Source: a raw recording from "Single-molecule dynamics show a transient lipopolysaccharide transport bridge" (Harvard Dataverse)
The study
The collection holds single-molecule TIRF movies of bacteria (inferred to be live Escherichia coli) with one labelled subunit (LptA, B, C, D or E) of the machine that carries lipopolysaccharide from inner to outer membrane. It was made to follow how single subunits move and how long spots last, under several inductions or LpxC inhibition, with controls.

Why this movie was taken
Control for extra wild-type LptC; cells carry the arabinose-inducible copy but got no arabinose. Yellow to white: labelled LptA, the periplasmic subunit (tag and dye unknown). Blue: cell bodies from one inverted phase-contrast still taken about 17 s earlier and repeated in every frame, so it cannot show change and may be offset. TIRF lights only the coverslip side. First 150 of 500 frames, 0.10 s apart, 0 to 15.2 s; no stimulus recorded. Crop 30.7 µm wide, 0.080 µm per pixel, smoothed, static background subtracted, fixed contrast, no bleach or drift correction. Brightness and spot counts are not comparable between movies. Spots may vanish by bleaching, blinking or leaving the lit zone; some may be dye on glass.

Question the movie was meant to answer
How do individual LptA spots behave over time, moving or staying put, without induced extra LptC?

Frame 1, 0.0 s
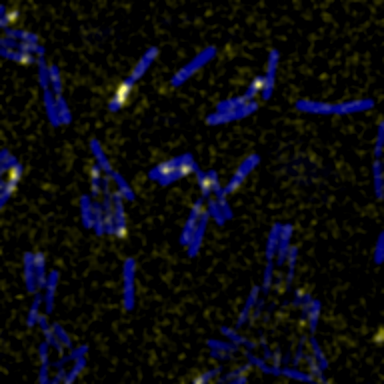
These rod-shaped bacteria, probably live *E. coli*, build lipopolysaccharide (LPS) at the inner membrane and must carry it across the periplasm to the outer membrane. Other work shows that LptB, with LptF and LptG, uses ATP to extract LPS and pass it to LptC. LptA then bridges LptC to the LptD/E translocon, which inserts LPS into the outer surface (PMC9972910). LptA is the only soluble link, so it can exist free in the periplasm or docked in a bridge. A free molecule should cross much of a cell within a few frames and blur, while one held at both membranes should stay nearly fixed. This control asks how LptA divides between those behaviours without induced extra LptC, which could otherwise offer more docking sites.

At the start, only a minority of cells show distinct LptA spots on the coverslip side. Two separate spots lie along one short cell or touching pair. One isolated rod is pinched at its middle, so it is probably dividing, and it holds a much brighter, elongated signal in one half, probably several molecules or one moving during the exposure. Its other half carries only a faint, spread-out signal, which could be mobile LptA or the cell's own fluorescence. The compact spots suggest slow or bound LptA, but one frame cannot establish that. Cells without spots may still contain unlabelled, fast-moving or unlit LptA, and signal lying off the cells, as at the field's edge, may be dye on glass.

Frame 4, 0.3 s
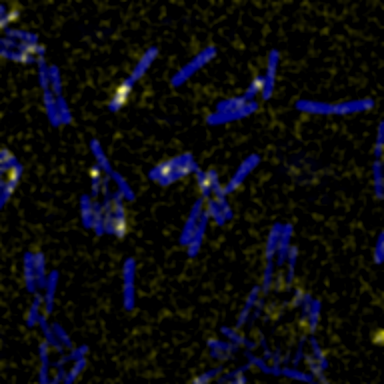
Several LptA molecules, or small groups of them, stay in place for longer than free diffusion should allow. A soluble periplasmic protein moving at a few µm²/s would typically travel more than 1 µm in 0.3 s, yet the spots in the short cell or touching pair and at the neighbouring cell junction hold position in each frame. These LptA molecules are therefore probably attached to something. A full bridge is one candidate, but LptA held only by inner-membrane LptC might drift just a few tenths of a micrometre, so this interval cannot separate the two.

In the isolated rod, the elongated signal now resolves into two maxima roughly 0.8 µm apart, both staying in the same half of the cell. That favours at least two slow LptA sources over one molecule smeared by motion. One spot in the pair dims only in the latest frame, which could be blinking, bleaching or noise, so it is not yet evidence of release.

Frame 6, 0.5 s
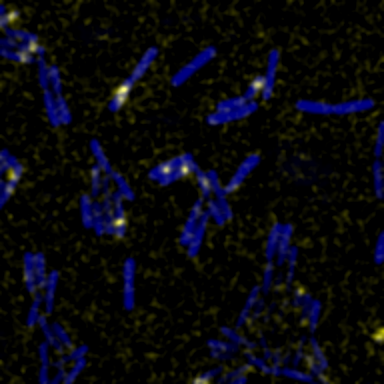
LptA in the short cell or touching pair remains at two sites about 1.5 µm apart. The spot that had dimmed at 0.3 s is bright again at essentially the same place in the next two frames. This argues against lasting release, since a freed LptA should have diffused away. A blink, noise or brief axial movement out of the lit zone is more likely than departure followed by another molecule docking at exactly the same site. The rod's LptA also stays in its original half, supporting restricted movement on this timescale.

Elsewhere, LptA at the tip of a cell cluster brightens for one frame at 0.3 s and then dims, but faint signal stays at the same place at 0.4 and 0.5 s, so this is flicker at an occupied site and not a departure. LptA at the opposite end of that cluster behaves differently: its spot shifts another 0.4 µm and now lies about 0.8 µm from where it began, along the rods. That pace is within reach of an inner-membrane protein (about 0.4 µm²/s for a model one, PMC4276291), so LptA carried by LptC is possible, though changing overlap between neighbouring emitters could also shift its peak.

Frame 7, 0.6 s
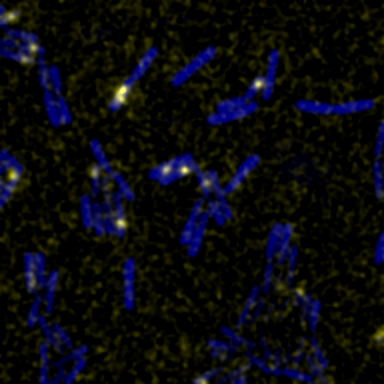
LptA at the end of the cell cluster recovers in place: the spot that had dimmed to a trace by 0.5 s is distinct again at 0.6 s. Because signal never left the site, the dip looks like flicker of dye or a brief move toward the edge of the lit zone, not release and fresh docking.

The other LptA populations keep their positions. Both sources in the short cell or touching pair stay put, as does the one at the neighbouring junction, extending their confinement to at least a few tenths of a second. In the isolated rod the two maxima stay between 0.7 and 0.8 µm apart, a change too small to separate from noise in overlapping, very bright emitters, so nothing there suggests drift or directed movement.

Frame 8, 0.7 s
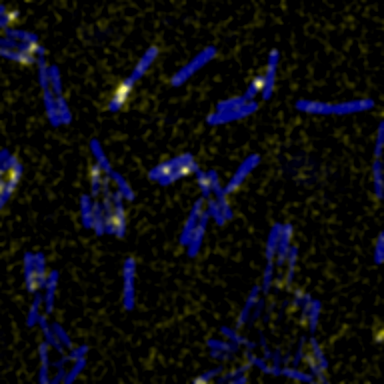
One LptA population now looks more mobile than the others. At the end of the cell cluster where several rods lie side by side, the spot's peak shifts about 0.3 µm in one frame and becomes dimmer and broader. If this is one molecule, it is not firmly anchored. A step this size could fit LptA carried by inner-membrane LptC, while freely diffusing LptA should usually have blurred or left. But the shift runs across the rods rather than along them, so it could be travel around one cell's circumference or one emitter fading as another brightens in the adjacent cell. A single step cannot decide.

LptA in the short cell or touching pair holds both sites, and the spot at the cluster's other end also persists, as expected for attached molecules. In the isolated rod, the two maxima remain distinct with unchanged spacing.

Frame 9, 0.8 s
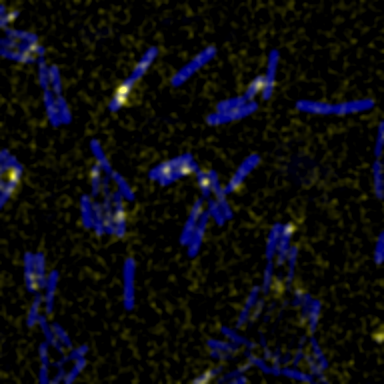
LptA is now resolved at a cell end where the previous frame showed only faint signal: a compact spot appears within one 0.1 s step at the tip of a rod in the cluster of parallel cells. A fast periplasmic LptA could have slowed there by docking on LptC or a bridge, since freely diffusing molecules blur out of view. A dye switching on, or a molecule entering the lit zone, would look the same, so persistence is the test.

LptA at the junction beside the short cell or touching pair brightens without moving, so its dimmer phases look more like flicker than turnover. Both sites in the pair and both maxima in the isolated rod also remain.

By contrast, LptA in the side-by-side rods shifts again, by about 0.65 µm, while staying dim. It now lies about 1.4 µm along the rods from where it began at 0.0 s, after a run of steps that almost all carried it farther from that end. Loosely held LptA near the fast end of membrane diffusion could do this, and so could alternating emitters. Another spot, where two rods meet, dims and stretches, perhaps moving during the exposure.

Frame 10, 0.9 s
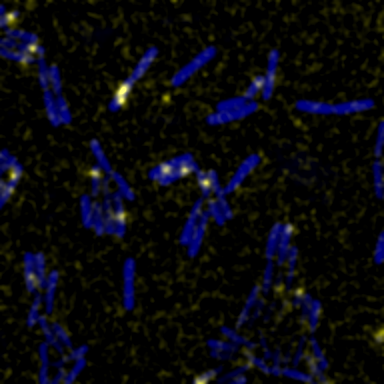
LptA in the short cell or touching pair still occupies both sites, and the neighbouring junction spot is equally fixed, now across 0.9 s. At 0.3 s, LptA riding on inner-membrane LptC could not be separated from a full bridge. A typical inner-membrane protein (roughly 0.1 µm²/s) would probably wander about half a micrometre in this time, so near-zero net movement now favours LptA anchored at both membranes. Aggregates, or replacement by a nearby emitter, remain possible.

LptA at the crowded cells' tips also persists in this frame, one spot brighter and another dimmer, so these are not single-frame flashes. Yet a compact spot has just appeared about a micrometre from the nearest rod. Probably dye on glass or noise, it shows that abrupt appearance alone is not evidence of docking.

The isolated rod keeps both maxima, and faint LptA at the base of a rod beside the junction dips within its usual flicker without leaving its site.

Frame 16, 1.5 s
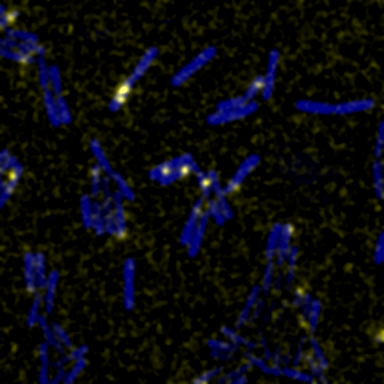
LptA in the side-by-side rods gives a candidate for release and recapture, though the molecule's identity is not secure. After its run along the rods its spot holds one site from 0.8 to 1.1 s, is lost or too faint to resolve from 1.2 to 1.4 s, and at 1.5 s a spot stands at the rods' end, about 1.6 µm back. Membrane-bound LptA at roughly 0.1 µm²/s would typically cover only about 0.4 µm in that gap, whereas free periplasmic LptA could cross it and dock again. Bleaching at one site and a second emitter switching on, or an adjacent cell's LptA, would look the same.

LptA in the short cell or touching pair and at the neighbouring junction flickers but does not travel, strengthening the case for anchoring. The isolated rod keeps its LptA in the same half, and the faint LptA at the base of the rod beside the junction is still there. The off-cell flash lasted only one frame.

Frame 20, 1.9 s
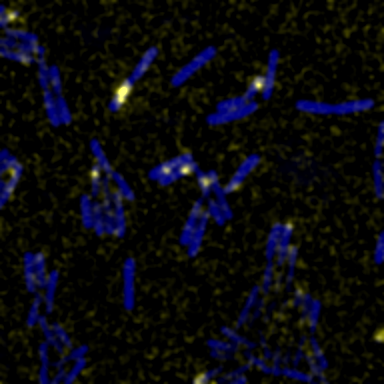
The interval weakens the release-and-recapture reading at 1.5 s. The LptA spot at the end of the side-by-side rods is gone by 1.6 s and does not return by 1.9 s, so if it was a docking, it lasted about 0.1 s. A brief pause of a diffusing molecule or a single flash of dye fits as well. By contrast, LptA at the opposite end of that cluster keeps its site throughout, as expected of attached protein.

In the cell at the left edge, a bright LptA spot falls to about half between 1.6 and 1.8 s and keeps that level at the same place, with no comparable spot appearing nearby. Loss of one of two or more labelled LptA molecules sharing a site would look like this, whether one unbound into fast periplasmic diffusion, bleached or entered a long blink.

LptA in the short cell or touching pair keeps both sites with ordinary flicker, extending its anchoring to 1.9 s. The isolated rod's maxima stay about 0.8 µm apart in the same half.

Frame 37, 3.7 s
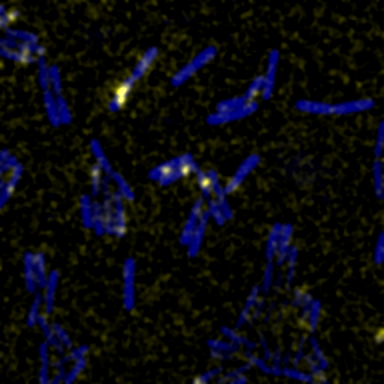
One long-held LptA population is lost while others stay anchored. Where two rods meet beside a small cell group, LptA keeps its site at a steady level until 2.9 s, then the spot disappears by 3.1 s and has not recovered there by 3.7 s. This abrupt loss, in one step, fits single-dye bleaching or release into fast periplasmic diffusion. Faint signal about 0.8 µm along the rod at 3.7 s is too weak to call recapture.

LptA in the short cell or touching pair and at the neighbouring junction has now held position for 3.7 s. Typical membrane diffusion should have carried it about a micrometre, so a bridge to the outer membrane, or another immobile assembly, is increasingly likely.

Near the large cluster's narrow end, LptA signal shifts about 1 µm inward by 2.9 s, holds there to 3.6 s, then is lost; hopping between docking sites or two alternating emitters could explain this. LptA also reappears at the side-by-side rods' end at 3.4 s and remains, dimmer, at 3.7 s, so that region may be more than a one-off flash.

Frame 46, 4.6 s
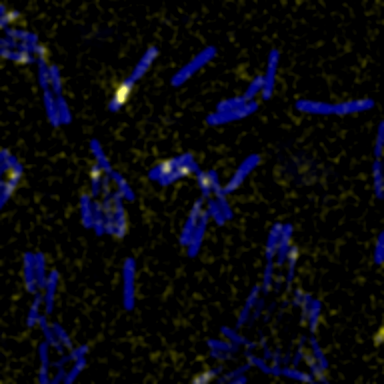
LptA brightens at a second site in the left-edge cell. The spot that halved at 1.7 s has not recovered; a faint neighbour about 1.1 µm away flares from 3.8 s, is strongest at 4.0–4.5 s and dims again by 4.6 s, while the first site stays at its reduced level. Two slow LptA populations changing brightness independently explain this better than one molecule hopping, and the earlier loss may still be bleaching or release.

At the side-by-side rods' end, LptA brightens at 4.0–4.1 s about 1 µm from its 3.7 s site, then is lost by 4.3 s. Brief docking or blinking would both fit. The spot at the cluster's opposite end remains.

LptA in the short cell or touching pair keeps both sites to 4.6 s, and the junction spot dims in place, probably by flicker, so anchoring still holds. In the isolated rod the source nearer the pole brightens from about 4 s without moving, perhaps as another dye there switches on or another LptA joins. The faint signal near the lost meeting-rods spot has gone, giving no support for recapture.

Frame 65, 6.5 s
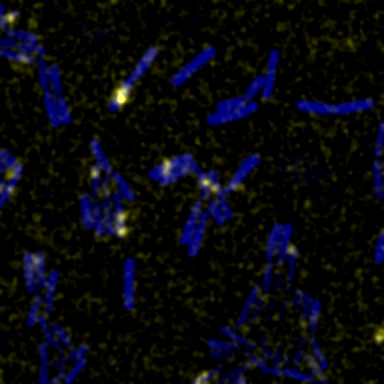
One of the two long-held LptA populations in the short cell or touching pair drops in a single step. It is distinct until 5.3 s, then falls by 5.5 s to about a third of its level and stays there to 6.5 s, while its partner remains. The step fits bleaching of one dye or release of one LptA from a bridge into fast diffusion, though a long blink is possible; the faint remainder may be a dimmer LptA at the same site. Occupancy of at least 5.3 s is a minimum: the site was already occupied at the start, and dye loss could have cut it short. Beside the partner, a new LptA source has stood about 0.5 µm away since 4.5 s, persistent enough to suggest docking or a dye switching on.

LptA at the side-by-side rods' end holds near one site from 4.7 to 5.5 s, vanishes for about 0.2 s, and returns about half a micrometre nearer the end, staying to 6.5 s. From 6.0 s a second LptA spot coexists about 1 µm away, so alternating emitters now explain the earlier jumps there better than one hopping molecule.

The lost meeting-rods site flashes for one frame at 4.8 s, as a blink or brief docking would. The isolated rod's source farther from the pole weakens to about 60% around 6–6.5 s. A second spot also stands beside the junction at 6.5 s, too recent to call docking.

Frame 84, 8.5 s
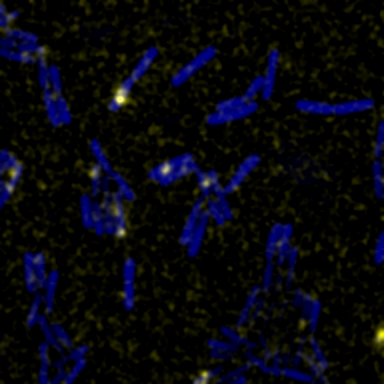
LptA beside the junction gives a good candidate for a mobile, membrane-held state. The spot that was new at 6.5 s shifts by about 0.4 µm by 6.8 s, is lost for two frames, and is seen again at 7.1 s about 0.5 µm farther in roughly the same direction, while the junction LptA, under 1 µm away, stays fixed, which rules out stage drift. About 0.8 µm in 0.6 s is far slower than expected for free periplasmic LptA and lies within the range of inner-membrane proteins (about 0.4 µm²/s for a model one, PMC4276291), as LptA carried by LptC would be. The spot is gone by 7.5 s, through release, bleaching or overlap with its neighbour; successive emitters in crossing cells could mimic the track.

In the short cell or touching pair, the site that dropped at 5.4 s shows only its faint remainder, brightest for a frame at 8.2 s, so there is no recovery. The extra LptA source that stood about 0.5 µm from its partner is lost by 8.2 s, after some 3.6 s, while the partner, the junction spot and the side-by-side rods' end remain occupied. A spot set back from the large cluster's narrow end, present from 6.5 s, is lost after 7.8 s.

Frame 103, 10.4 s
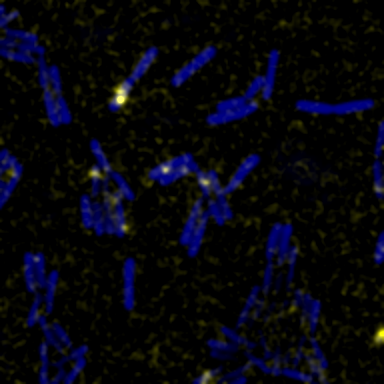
LptA in the short cell or touching pair is firmly held at only one of its two original sites. The other still shows just the faint, flickering remainder left after its 5.4 s drop, at well under half its first level, so the lost signal has not come back. Bleaching or release therefore remains more likely than a blink, and because those two look alike the 5.3 s occupancy cannot be read as a bridge lifetime.

At the side-by-side rods' end, LptA keeps its site through 10.1 s, then dims with a small shift too recent to interpret. A second spot about 1.7 µm away is clear for only one frame at 9.1 s while the end spot persists, so it is probably another molecule pausing or flashing.

The cluster's opposite end, the junction and the isolated rod all retain LptA, the rod's again as two maxima about 0.7 µm apart. The faint LptA at the base of the rod beside the junction, held since the start, is lost by 9.6 s. In the left-edge cell, the second LptA site fades after 8.8 s and is empty by 9.4 s, through release or dye loss.

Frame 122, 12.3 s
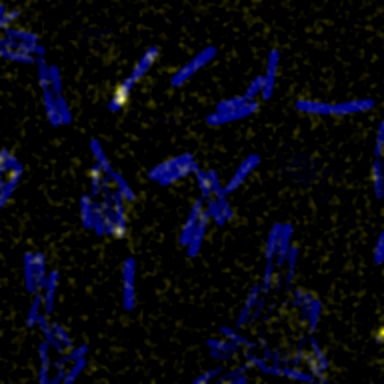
LptA is lost from the remaining bright site in the short cell or touching pair. It is clear to 11.2 s, falls over the next half second and is close to the cell's background by 11.8 s. Its occupancy of at least about 11 s is again only a minimum. The partner site does not follow: its faint remainder continues unchanged. At the junction next door, LptA drops to a little over half at about 10.8 s and keeps that level at the same place, as when one of several labelled LptA molecules bleaches or leaves. These losses are not simultaneous and other spots keep their brightness, so a shift of the cells out of the lit zone is unlikely.

In the side-by-side rods, the end spot is lost by 11.0 s, and LptA lights up toward the opposite end of one rod at 11.3 s. It stays within about 0.25 µm until 11.9 s, shifts about 0.3 µm at 12.0 s and is then gone, while the original end becomes occupied at 12.2 s, about 2.6 µm away. Free LptA at 2–3 µm²/s would typically cover only about 1 µm in that 0.2 s, so separate emitters are likelier than release and recapture. The isolated rod and the cluster's opposite end retain LptA.

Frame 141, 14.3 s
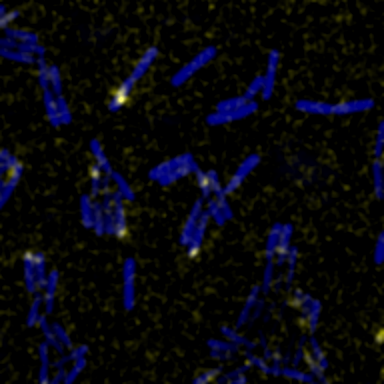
LptA persists at the junction beside the short cell or touching pair at its reduced level, flickering up in single frames such as 14.3 s but with no lasting recovery. In the pair itself one site is close to background and the other keeps its faint remainder, so each loss there has lasted, which favours dye bleaching or release over short blinks. At the base of the rod beside the junction, LptA flashes for a few tenths of a second at 12.5–12.7 s and is lost again, as brief docking or blinking would appear.

At the end of a rod below the junction, LptA appears by 13.6 s and stays within a few tenths of a micrometre in each frame to 14.3 s. That favours docking or a dye switching on in attached LptA over a passing free molecule.

LptA at the side-by-side rods' end is brightest until about 13.1 s, then falls to roughly half as its peak moves about 0.3 µm to a fixed point nearer the end. Two attached LptA sources, the brighter one lost, would explain this. The cluster's opposite end and isolated rod keep their sites. A bright off-cell spot also fades and recovers without moving, probably dye on glass, so fixed, flickering signal alone cannot prove a bridge.

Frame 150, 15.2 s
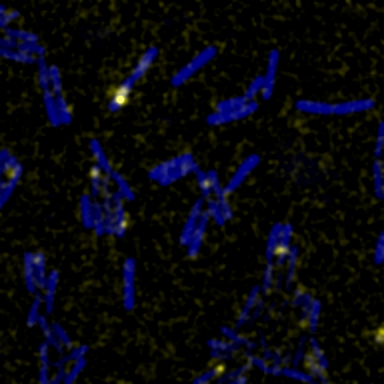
LptA at the rod end below the junction was held only briefly: the spot that appeared by 13.6 s is lost by 14.5 s, with at most faint signal there afterwards. Short-lived docking fits, but so does dye loss or blinking.

In the side-by-side rods, the end spot fades by 14.6 s. LptA then appears about 1 µm farther along the rod at 14.9 s and lies about 0.4 µm back toward the end at 15.1–15.2 s. That last step suits LptA carried by inner-membrane LptC, but alternating emitters remain likely for the rest. A lower-cluster spot changes position by about 0.8 µm along a rod to its end between 14.8 and 15.0 s and stays there. That is fast for a membrane protein, so a brief release and re-docking, or one emitter replacing another, fits better than slow drift.

LptA at this cluster's opposite end, the junction and the isolated rod stays put, flickering. In the short cell or touching pair, the site lost at 11.4 s has been near background for almost 4 s and the one that dropped at 5.4 s has stayed faint for almost 10 s, making bleaching or release more plausible than blinking.

Without induced extra LptC, long-confined LptA thus coexists with brief or shifting spots, but neither dwell times nor proportions follow from these traces.

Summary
LptA is the soluble link that carries LPS across the periplasm, bridging inner-membrane LptC to the outer-membrane LptD/E translocon. Free LptA should blur within a frame, membrane-held LptA should drift, and LptA held at both membranes should stay nearly fixed.

From 0 s, a minority of cells held compact LptA spots. At the junction, at the far end of the side-by-side rods' cluster and in one half of the isolated rod, LptA was still in place at 15.2 s, flickering. Several sites lost signal in lasting steps. In the short cell or touching pair, which had two sites about 1.5 µm apart, one fell to about a third at 5.4 s and stayed faint to the end; the other was lost at 11.3–11.8 s. The left-edge cell's main spot halved at about 1.7 s, and the junction fell to a little over half at about 10.8 s. Where two rods meet, LptA lasted until 2.9 s, was gone by 3.1 s and flashed once at 4.8 s. Other spots were brief or shifted, including one in the side-by-side rods (0.0–1.1 s) and one beside the junction (6.5–7.4 s).

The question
The movie answers this partly. Without induced LptC, many visible LptA spots stay put for seconds. At the junction, the pair and the cluster's far end, positions scatter by only about 0.04 µm and do not spread over 2.5 s. That is too confined for free LptA and for typical membrane diffusion, and tighter than the roughly 0.27 µm radius to which the inner-membrane protein TonB is confined (PMC5147803), so bridges or other fixed assemblies are likely. Fewer spots shift at a pace compatible with LptA riding on LptC: about 1.4 µm by 0.8 s, and about 0.8 µm in 0.6 s at 6.5–7.1 s. None is a secure single-molecule track. Losses in one step suit bleaching of a single dye as well as release, so binding lifetimes remain unknown. Freely diffusing LptA is largely invisible here, and one control cannot show any effect of extra LptC.

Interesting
1. Some LptA sites lost only part of their signal in one step and kept a dimmer, equally fixed remainder for seconds (the left-edge cell, the pair's site lost at 5.4 s and the junction). Several LptA molecules may share a site, as neighbouring bridges or an LptA chain might, or unrelated emitters may overlap. The steps are clear, their cause is not. Two-colour imaging with labelled LptD, plus dye bleaching and blinking measured in fixed cells, would test it.

2. The isolated rod is pinched at its middle, probably dividing, and kept bright LptA in one half throughout as two sources about 0.7 µm apart. Its brightest point moved toward the pole because the source nearer the pole brightened at about 4 s and the other weakened at about 6–6.5 s, with no clear travel between them. The other half held only a faint, even signal that did not fade over 15 s, which could be mobile LptA or the cell's own fluorescence. The bright half could hold a cluster of bridges or an aggregate. Counting bleaching steps, an unlabelled control and an LptA mutant that cannot assemble bridges would help.

3. Several persistent LptA spots lie at cell ends or junctions, and other rods show no distinct spot. This might mean preferred docking sites or uneven labelling. Low confidence, because the outlines may be offset and cells overlap. Mapping spots in many isolated cells with a simultaneous membrane stain would test it.

